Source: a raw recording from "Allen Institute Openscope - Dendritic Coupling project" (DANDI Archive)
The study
The project images distal apical dendrites and cell bodies of cortical pyramidal neurons together in awake mice, and asks whether their coupling depends on how well visual input matches predictions. Mice were habituated to Gabor-patch sequences and natural movies, whose patterns were violated in later sessions.

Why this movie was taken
It is one excerpt of many recordings, not chosen for its content; here the movies play in their habitual forward direction. Head-fixed male mouse 660986 (Rbp4-Cre;Camk2a-tTA;Ai93, 77 days old), visual area PM, free to run on a wheel. Two-photon GCaMP6f in layer 5 pyramidal neurons; brighter means higher calcium. Left: nominal depth 10 µm, aimed at apical dendrites. Right: 359 µm, aimed at cell bodies. Both planes were recorded simultaneously at 11.2 Hz; a bright cell can ghost in the other panel. Movies: 'Touch of Evil' 0.8-9.8 and 10.8-19.8 s, 'flower' 20.8-29.8 s, 'worms' 30.8-39.8 s, 'Touch of Evil' from 40.8 s; blank screen between. Mean running speed 23-46 cm/s throughout. Clip 0-42.55 s, 160 frames, each averaging 3 raw frames; motion-corrected and denoised by the authors; fixed contrast set separately per panel, gamma 0.7. Scale not recorded; picture may be rotated or mirrored.

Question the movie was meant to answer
What calcium activity occurs in each plane during familiar forward movies, and is any of it related between planes, or to the movies or running?

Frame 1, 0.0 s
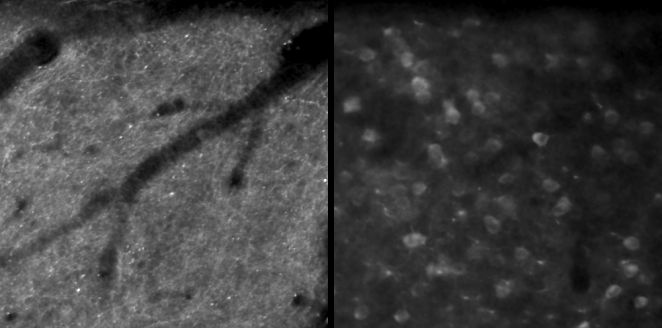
Layer 5 pyramidal neurons of visual area PM are being watched at both ends. At the deep plane, cell bodies turn synaptic drive into spikes, and each spike lets calcium in through voltage-gated channels. Near the pia, apical tufts generally receive much long-range and feedback input. Back-propagating spikes and dendritic calcium spikes can link the two ends, and the experiment asks how tightly they are linked while the mouse watches movies it already knows. GCaMP6f reports the calcium, rising quickly and decaying over hundreds of milliseconds, so it follows bursts better than single spikes.

The screen is still blank, and the mouse is running. Dozens of somata are visible, several as rings with dim centres because the sensor is largely kept out of the nucleus. A few are brighter, including a broad soma in the lower part of the close-up, but one frame cannot separate recent firing from high GCaMP expression or better focus. In the superficial plane, densely interwoven processes form a fine mesh with scattered bright puncta, probably dendrites cut in cross-section or spines. Unlabelled blood vessels run through it as dark branches. No tuft branch stands out as strongly active, and none can be traced to a particular soma.

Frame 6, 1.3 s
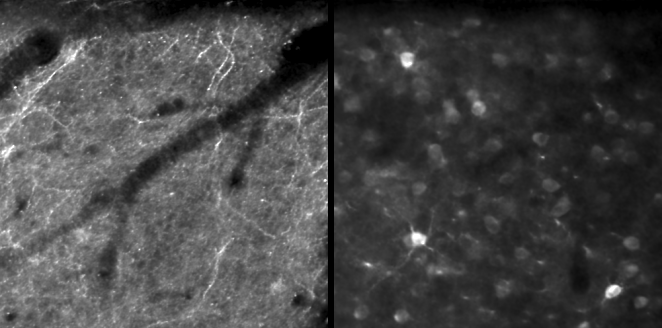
A sparse group of layer 5 neurons fires strongly just after the first movie starts, and many tuft branches near the pia load with calcium at about the same time. Before the movie, only a few isolated branch segments had lit up, mostly beside the large vessel at one edge, and these were fading by 1.1 s without an obvious matching somatic burst. Two or three somata began to brighten by 1.1 s. By 1.3 s three are intense, one with its basal dendrites filled in, while most neighbours stay dim. Such a jump within one averaged frame suggests bursts of spikes.

The long tuft branches also appear between 1.1 and 1.3 s. Back-propagating spikes, dendritic calcium spikes, or common input to both ends could explain this. Sampling cannot order the two planes finely, and the tufts may belong to somata outside the field. Onset of the movie is a plausible trigger, but one coincidence during running does not prove it.

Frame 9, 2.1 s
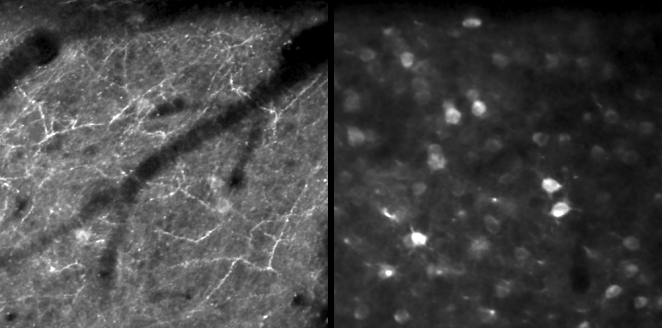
Layer 5 activity passes from one small set of neurons to another rather than spreading or stopping after the first volley. Two of the early somata fade over this interval, as expected when firing slows and calcium is cleared. The cell with visible basal dendrites stays intense throughout, probably because repeated bursts keep calcium entering. Another soma peaks around 1.6-1.9 s, and two adjacent neurons climb from 1.6 s and are bright by 1.9 s, while many neighbours remain dim.

The tufts turn over too: the first branches dim, and different long, forked branches, some faint at 1.9 s, stand out by 2.1 s. Whole connected stretches light up, which favours regenerative dendritic or back-propagated spikes over scattered single-synapse inputs. The hazy round patches among them match bright deep somata and are probably ghosts, not tuft activity. The staggered recruitment could follow changing movie content, running or internal dynamics, so movie onset alone is too simple an explanation.

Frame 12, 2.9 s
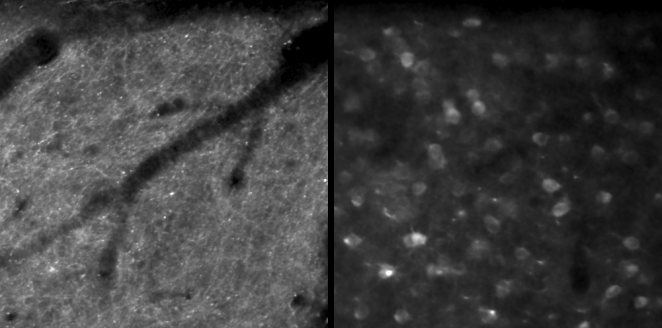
The layer 5 volley ends here, and the tufts go quiet faster than the cell bodies. Tuft branches are still loaded at 2.4 s, with a few branches beside the large vessel and below it brightening further. By 2.7 s most have sunk back into the mesh, and by 2.9 s almost none stand out. The two adjacent somata dim more gradually and remain visible at 2.9 s, as does the cell with basal dendrites, now weaker. Thin dendrites probably clear calcium faster because pumps have more membrane per volume, but continued low-rate somatic firing would look similar.

The movie is still playing, so visual drive alone does not hold this state; changing content, adaptation or a shift in internal state could end it. Somata are not uniformly silent: one near the edge brightens from 2.4 s and a few others rise faintly by 2.9 s, without a comparable tuft response. The hazy superficial patches fade with the deep somata, supporting their reading as ghosts.

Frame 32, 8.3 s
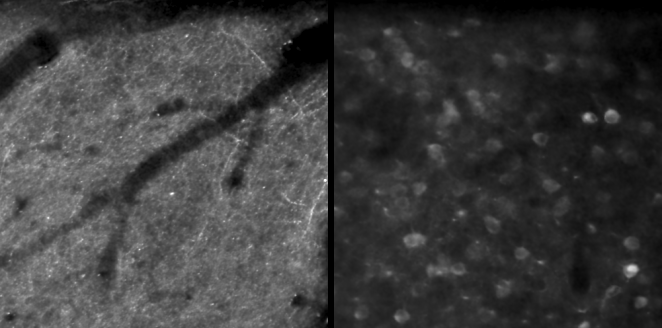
Layer 5 PM settles into sparse, asynchronous firing after the opening volley, with a few neurons active at a time while the same familiar movie plays. The two adjacent somata fade by 3.7-4.8 s. A dim neuron is intense at 6.2 s, with its proximal dendrites faintly filled, and near baseline by 7.5 s, as expected after a short burst. Another rises at 7.0 s, stays intense to 7.5 s and is dimmer at 8.3 s, when its neighbour and a more distant soma are bright.

Tufts are also activated in discrete episodes, at 4.8, 6.2 and 7.0-7.2 s, each gone within about half a second, and a different set beside the large vessel is lighting up by 8.3 s. Whole-branch filling again suggests dendritic or back-propagated spikes. Each episode has deep partners in time: compact points at 4.8 s, at least two somata at 6.2 s, and the newly intense soma at 7.0-7.2 s. By 7.5 s most of those branches have cleared while that soma is still bright, leaving a compact superficial patch at its position, probably a ghost. The planes differ here mainly in how long calcium lasts. Matched timing does not show which soma owns which branch.

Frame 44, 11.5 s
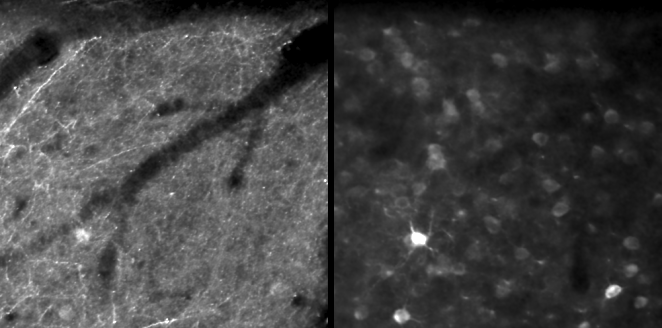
Layer 5 PM goes quiet in the blank, then fires a new volley soon after the same movie restarts at 10.8 s. As the first showing ends, single neurons still take turns: one soma peaks at 8.8 s, another at 9.6-9.9 s, and a tuft branch beside the corner vessel lights at 9.9 s. By 10.4 s both planes are near baseline, and at 11.0 s only a short branch stands out. By 11.2 s a soma with filled dendrites is already bright, and by 11.5 s it is intense while many long tuft branches load.

This is the cell whose basal dendrites filled at 1.3 s, and a soma near the edge that fired with it then fires with it again. The long straight branch beside the corner vessel loads with them at both onsets. The same cells returning about 0.7 s into the same movie strengthens the case for a visual trigger; running alone explains it poorly, since the mouse ran throughout. Two onsets remain few, and shared input could still link the planes. The compact superficial patch matching the intense soma is probably a ghost.

The broad soma noted at 0.0 s is probably two overlapping neurons: only one side fires here.

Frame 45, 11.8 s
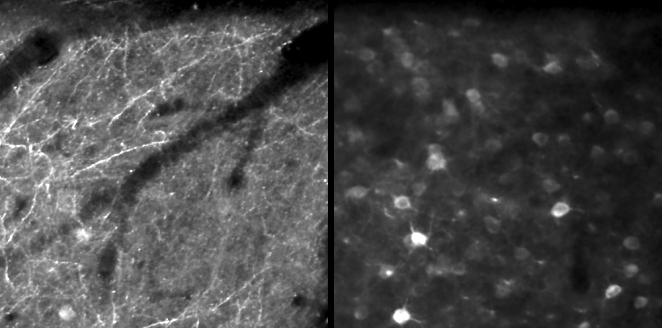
Layer 5 PM's second volley is still recruiting neurons, and both ends of the population gain calcium within about 0.3 s. The soma with filled dendrites stays intense, a second strengthens, and at least half a dozen dim somata brighten, two of them strongly. Many neighbours barely change and one bright soma fades slightly, so this is selective recruitment rather than a general rise.

Many tuft branches load together. One along the large vessel, faint at 11.5 s, now shines along its length, as do forked branches near the field edge, whereas the long branch beside the corner vessel is already dimming. This staggering suggests separate dendritic events, probably in different cells, rather than one tuft-wide wave. Back-propagating bursts, dendritic calcium spikes and shared visual drive all remain possible.

Round superficial patches at the positions of the strengthening and newly bright somata rise with them, supporting their reading as ghosts.

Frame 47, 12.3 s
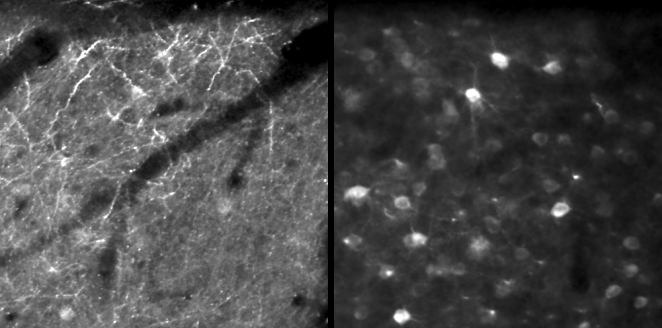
Layer 5 PM hands its second volley to a new set of neurons. Four somata that were dim to moderate at 11.8 s are bright by 12.0 s; three of them brighten further by 12.3 s while the fourth holds level. One has calcium filling several thin processes, probably proximal dendrites, consistent with a sustained burst. The previously intense soma with filled dendrites fades, as do a separate pair of touching somata and a neuron near the edge, while another stays bright.

The tufts turn over more abruptly: the earlier long branches weaken at 12.0 s and are mostly gone by 12.3 s, when a different, densely forked set fills beside the large vessel. The new somata began rising one sample earlier, but back-propagation takes only milliseconds, so this lag cannot be conduction time. Later dendritic spikes or other cells' tufts are possible. Compact swellings among the branches at somatic positions may include ghosts.

A similar handover followed the first onset after about a second, and some of the same later cells took part, including one of the two adjacent somata bright at 2.1 s. That hints at content-driven sequencing, though internal dynamics could also repeat.

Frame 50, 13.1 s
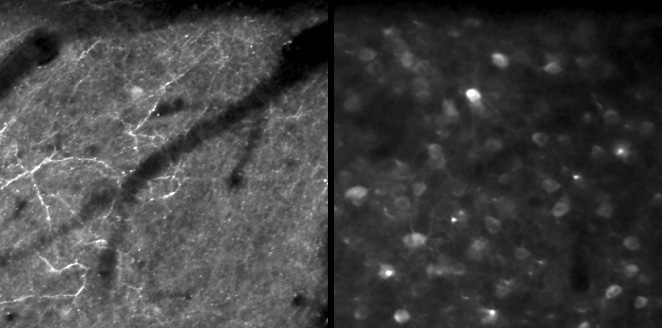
Layer 5 PM's second volley winds down at the cell bodies while a last set of tufts activates. Four of the five bright somata fade. The one with filled processes stays intense, but its proximal dendrites dim and its superficial ghost weakens, so its burst is probably ending too.

By 12.6 s a thick, many-branched tuft fills with calcium across its visible arbor within one averaged frame, followed by only slow fading. Forks beside the small vessel and lower branches load with it, just as the densely forked set begins to fade. Such coherent filling favours a regenerative dendritic event or back-propagated burst.

No ring-shaped soma surges with these tufts. Instead, a few compact points brighten at depth from 12.6 s, one ringed by short processes by 12.8 s. These could be apical trunks in cross-section or the edges of somata, perhaps of deeper cells that own the tufts. Dendritic spikes with little somatic firing, or somata outside the field, would also fit.

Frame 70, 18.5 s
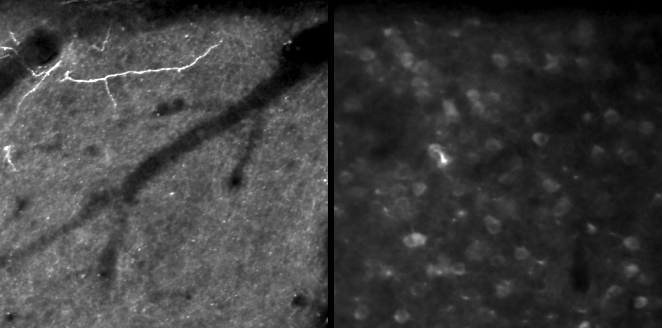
Layer 5 PM drops out of its second volley into sparse events at the cell bodies and tufts, some repeating the first showing. By 13.9 s the tufts have mostly cleared, whereas several somata fade more slowly. The soma near the edge that led both volleys bursts again at 13.4 and 16.1 s, 2.6 and 5.3 s into the movie; in the first showing it did so after 2.7 and 5.4 s. That precision favours movie content as the drive.

The dendrite-filled member of the broad overlapping pair is intense from 15.0 s, implying a strong burst. The straight and forked branches that loaded with it at 1.3 and 11.5 s load again at 15.0-15.3 s, with few other cells firing, so they are probably its own tuft. They have almost cleared by 15.8 s while the soma stays bright, then declines through 17.7 s, so prolonged somatic calcium need not come with sustained tuft calcium.

Other branches load near the opposite edge at 14.2-14.5 s. Between 17.9 and 18.5 s a long branch with a side shoot, barely visible since about 15.8 s, fills intensely along with branches around the corner vessel. One compact cell body beside a dim ring-shaped soma rises in the same samples; one event cannot prove they are one cell.

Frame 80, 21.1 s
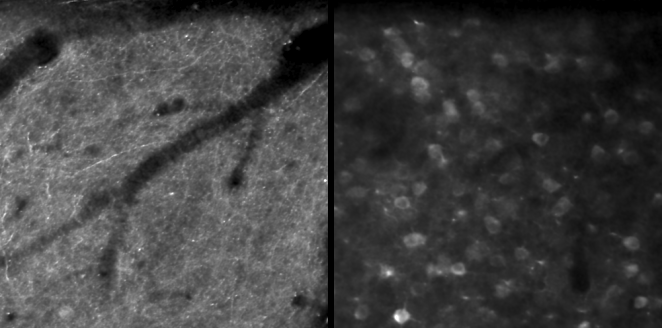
Layer 5 PM finishes the second showing with brief, staggered bursts, goes quiet in the blank, and starts recruiting again as the "flower" movie begins. The long tuft branch stays loaded at 19.0 s and is fading by 19.3 s, while the compact cell body that surged with it dims mainly by 19.8 s. They could belong to one cell, with the thin dendrite clearing calcium faster, but shared timing does not prove it.

At 19.8 s another tuft set loads on both sides of the large vessel, with one soma intense and several moderately bright. The intense one was already rising at 19.3 s, so the movie's end at 19.8 s cannot have started its burst. The same soma fired at 9.6-9.9 s, about 9 s into the first showing, so a late scene probably drives it. Most tufts have cleared by 20.3 s and both planes are quiet by 20.6 s, although the mouse ran throughout.

By 21.1 s, about 0.3 s into a different movie, several somata brighten, including one that also fired at 19.0 s, while only a few thin branches rise weakly. A third onset followed by recruitment strengthens the visual-trigger reading.

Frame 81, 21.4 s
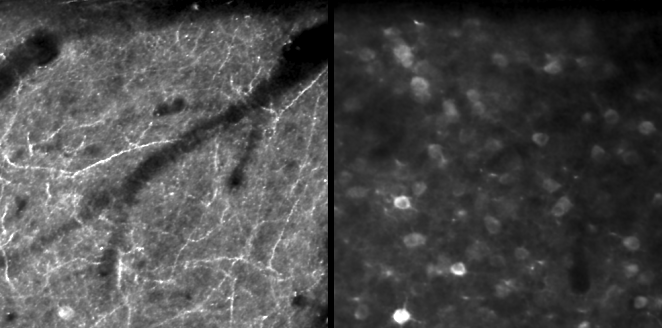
Layer 5 PM answers the "flower" movie with a full volley. Many tuft branches fill with calcium within one averaged frame, about 0.6 s after onset. Strong tuft loading followed both earlier onsets at a similar delay, so the appearance of a movie may set the timing. The members differ, however: the tuft pattern resembles the "Touch of Evil" volleys only weakly (correlation about 0.1, against 0.4 between those two), and the dendrite-filled soma that led them stays dim. Content therefore probably selects many of the cells.

A branch only faintly loaded at 21.1 s now shines along the large vessel and through a bend toward the field edge, while forked arbors fill elsewhere. The stretch along the vessel also loaded at 11.8 s, so some tufts join either film's onset. Such coherent, widespread filling suggests dendritic or back-propagated spikes in several cells.

Somatic recruitment stays selective: three somata are intense, one with short proximal processes visible, and a few others rise, but many barely change and one compact bright cell fades. Some somata brightened a sample before the tufts, perhaps because bursts strengthened later or the tufts belong to other cells. Hazy superficial patches at two intense somata's positions are probably ghosts; the thin branches are not.

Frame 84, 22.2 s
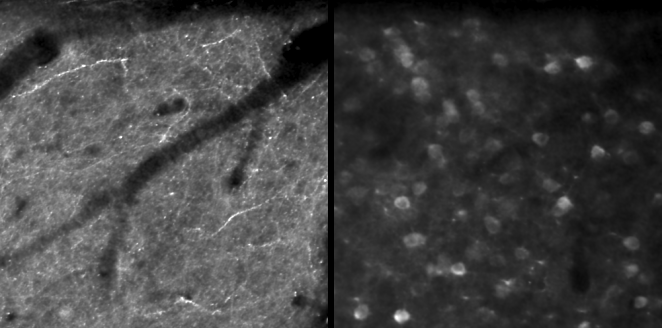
Layer 5 PM hands the "flower" volley to a new set of neurons about a second after onset, as it did after both "Touch of Evil" onsets. That weakens my suggestion that content drives this handover: a different movie gives similar timing, so onset dynamics such as adaptation and inhibition may set the pace, while content perhaps selects the cells.

The first tufts hold much of their calcium at 21.7 s, drop sharply by 21.9 s and are nearly gone at 22.2 s. The three intense somata fade more gradually. New recruits are staggered: a soma near the edge peaks at 21.7 s, another with a thin process by 21.9 s, and a third, only moderate at 21.9 s, is intense at 22.2 s.

Fewer tuft branches now load. The one beside the corner vessel, faint at 21.9 s, strengthens with that third soma; shared timing does not establish shared identity. The round superficial patch fades with its matching soma, again like a ghost.

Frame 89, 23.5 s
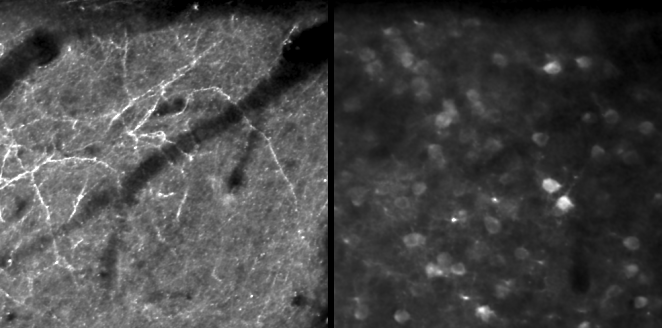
Layer 5 PM falls nearly silent in the tufts, then reactivates strongly mid-movie, so large tuft events do not need a movie onset. The onset tufts clear by 22.7 s, leaving one branch near the field corner, and somatic calcium drains more slowly. At 23.0 s one arbor is faintly loaded; by 23.3 s it and a separate forked arbor beside the large vessel are intense. More branches, including one crossing that vessel, strengthen by 23.5 s. Faint calcium followed by abrupt, branch-wide filling fits regenerative dendritic spikes or a back-propagated burst, probably in at least two cells.

The branched arbor that filled at 12.6-12.8 s is active again, and the same compact deep point rises and peaks with it. A specific point returning with a specific arbor, in a different film, makes it likely that the point is that neuron's trunk or part of its soma.

Few somata join. One is already rising at 23.0 s and intense at 23.3 s; its neighbour peaks later, and others rise while most stay dim. "Flower" content, internal dynamics or shared input could drive this; the hazy patches matching the neighbouring somata are probably ghosts.

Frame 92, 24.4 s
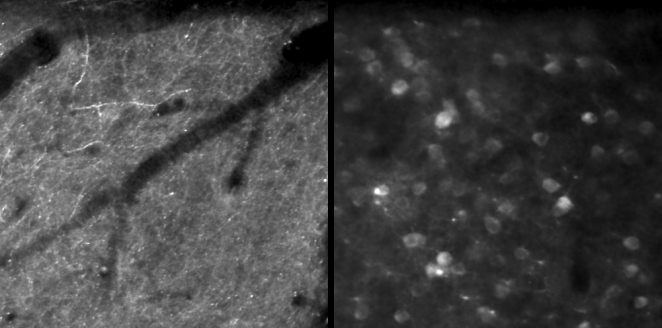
Layer 5 PM replaces the mid-"flower" burst with smaller, staggered tuft events, while cell bodies take turns more slowly. The large arbors dim sharply by 23.8 s and are mostly gone at 24.1 s, just as a bent branch beside a small vessel fills at 23.8 s, then fades by 24.4 s. The compact deep points fade with those arbors, faster than the ring-shaped somata, which fits thin trunks or other small compartments. The neighbouring somata drain gradually, while a soma in another touching pair and a lower cluster gain calcium through 23.8-24.1 s, so somatic firing outlasts the tuft burst.

At 24.4 s a long branch with a side shoot, already rising at 24.1 s, fills together with a branch near the corner vessel, and a compact cell beside a dim ring-shaped soma brightens over the same samples. The event looks like the pairing at 18.5 s, but the branch lies further from the corner vessel and the compact cell is a different one. This is therefore a second coincidence in time, not a repeat by the same structures. It could be one neuron's coupled soma and tuft, or two cells sharing input.

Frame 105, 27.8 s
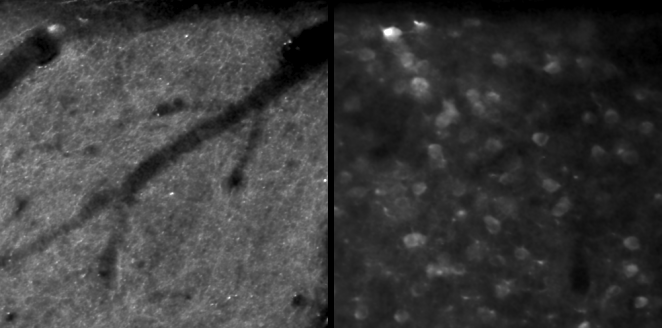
Layer 5 PM produces one more broad burst during "flower", then falls back to isolated bursts that leave the tufts almost silent before the movie ends. At 24.9 s many thin branches across the field are loaded with calcium, and the cell bodies are at one of their busiest moments, with about ten bright and five intense. One is the second member of the broad overlapping pair, firing while its dendrite-filled partner stays dim, which confirms two separate neurons. By 25.4 s just a few forks near the large vessel remain. The long branch with a side shoot is already weak at 24.9 s, while the compact cell that rose with it fades more slowly, by 26.2 s; thin dendrites clearing calcium faster would explain that order, but shared identity is unproven.

Branches around the corner vessel are loaded by 26.2 s, brighter at 26.5-26.8 s and gone by 27.3 s, when a nearby edge soma peaks with its processes filled. This soma is still dim at 26.2-26.5 s, so its burst cannot have started the tuft signal; the branches probably belong to another cell, or dendritic input preceded its firing. The compact patch beside the vessel follows the soma's rise and fall and is probably a ghost.

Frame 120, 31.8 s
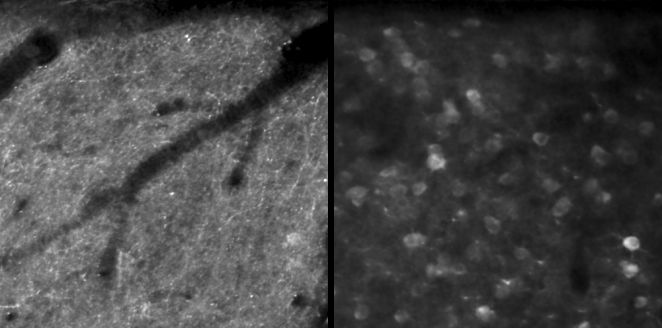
Layer 5 PM fires a discrete tuft burst just before "flower" ends, quietens in the blank, and reactivates after "worms" begins at 30.8 s. The edge soma drains through 29.2 s, when a few branches beside the large vessel are already faintly loaded. By 29.4 s a branched arbor is intense, and it peaks by 29.7 s, before the screen blanks at 29.8 s, so the movie's end did not cause it. Long branches near the field edge join by 30.0 s.

This is the arbor that filled at 12.8 and 23.5 s, and the same compact deep point rises at 29.2 s, peaks with it and fades by 30.5 s. Few other cells are active now, so shared population drive explains the match poorly; the point is probably this neuron's trunk or the edge of its soma. One broad soma is also bright at 30.0 s.

From 31.3 to 31.8 s several other somata brighten, whereas tuft filling stays weak and diffuse in every sample since onset, far below the earlier onset volleys. The "worms" response so far is therefore mainly somatic; tufts outside this shallow plane could still be active. The round superficial patch matching one active soma is probably a ghost.

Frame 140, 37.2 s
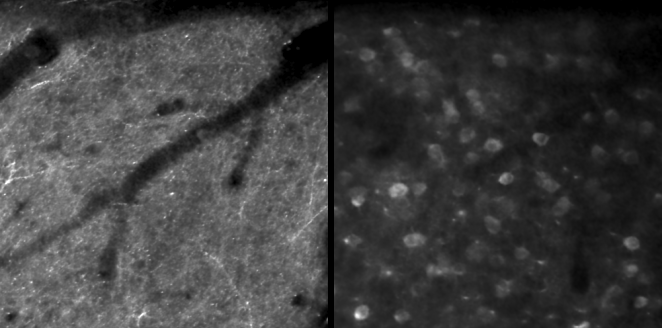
Layer 5 PM runs through "worms" in separate episodes in which cell bodies and tufts usually rise together. Around 32.1 s, 1.3 s after onset, many thin branches and the mesh between them gain calcium as about eight somata are moderately bright: a later, weaker onset response than those to the other films. An angular soma bursts at 32.6 s and is dim by 33.7 s.

At 34.3-34.5 s another soma is intense, with several proximal dendrites filled, implying a strong burst, and branches around the corner vessel and elsewhere load in the same samples. By 35.3 s that soma is much weaker, while branches on both sides of the large vessel load as about eight somata are active. The two planes therefore stay related without a movie transition, though no branch can be assigned to these somata.

The intense soma's superficial counterpart lies over the edge of the unlabelled vessel, where no neuron should be, the clearest evidence yet for a ghost.

The tufts are quiet at 36.4 s, then a forked arbor near the field edge and long branches elsewhere load weakly at 37.2 s, while a different handful of somata brighten. Content, internal dynamics or shared input could drive these late episodes.

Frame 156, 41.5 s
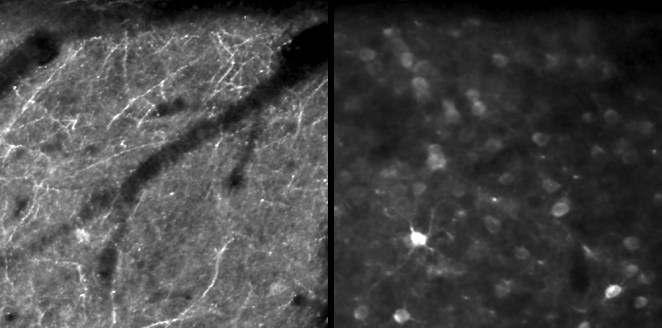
Layer 5 PM ends "worms" with one more joint event, lets its tufts fall silent through the blank, then loads many of them together about 0.7 s after "Touch of Evil" returns. At 37.7 s an arching branch across the large vessel loads as a soma near it in the pair active at 23.5 s begins to burst, peaking at 38.0 s. The same branch and soma rose together at 23.5 s and about 32.1-32.4 s, so they may be one cell. These branches have mostly cleared by 38.5 s, and no tuft burst accompanies the "worms" offset.

The blank is not silent at the cell bodies: one soma is bright at 40.1 s and fading at 40.7 s as another strengthens, with no visible tuft loading. Somatic firing can therefore occur without activity in these tufts, but their owners may lie elsewhere.

By 41.5 s the dendrite-filled soma of the first two "Touch of Evil" onsets is intense again, with the same branch beside the corner vessel and the same edge soma. It was silent at the "flower" and "worms" onsets, which favours selection by this film. Widespread tuft filling favours an onset response, through shared drive or dendritic spikes; continuous running alone explains it poorly.

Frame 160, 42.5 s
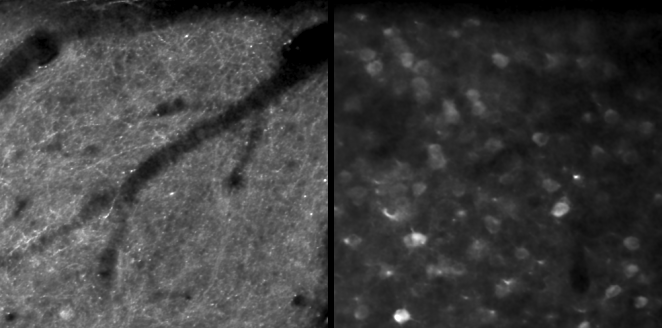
Layer 5 PM hands its "Touch of Evil" volley to a second set of tufts, then quiets near the pia while some cell bodies stay loaded with calcium. The first tufts are still bright at 41.7 s, when a long branch beside the large vessel, faint at 41.5 s, fills along its length. By 42.0 s most of the first set has dropped and a separate forked arbor stands out. Both later sets fade through 42.3 s and are nearly gone by 42.5 s, apart from a few thin remnants.

The dendrite-filled soma dims, leaving both members of the overlapping pair visible. Two other somata peak around 42.0 s, one remaining intense. A compact deep point brightens from 41.7 s and a crescent by 42.0 s, alongside the later tufts; these may be trunks or edges of their parent cells. Point and crescent each appeared in an earlier "Touch of Evil" volley.

Handover about a second after onset now recurs across both films, so onset dynamics such as adaptation or inhibition may set the pace. Yet this volley repeats the 11-12 s one closely, early with early and late with late, in both planes, so the order of cells is probably set by the film's opening scenes.

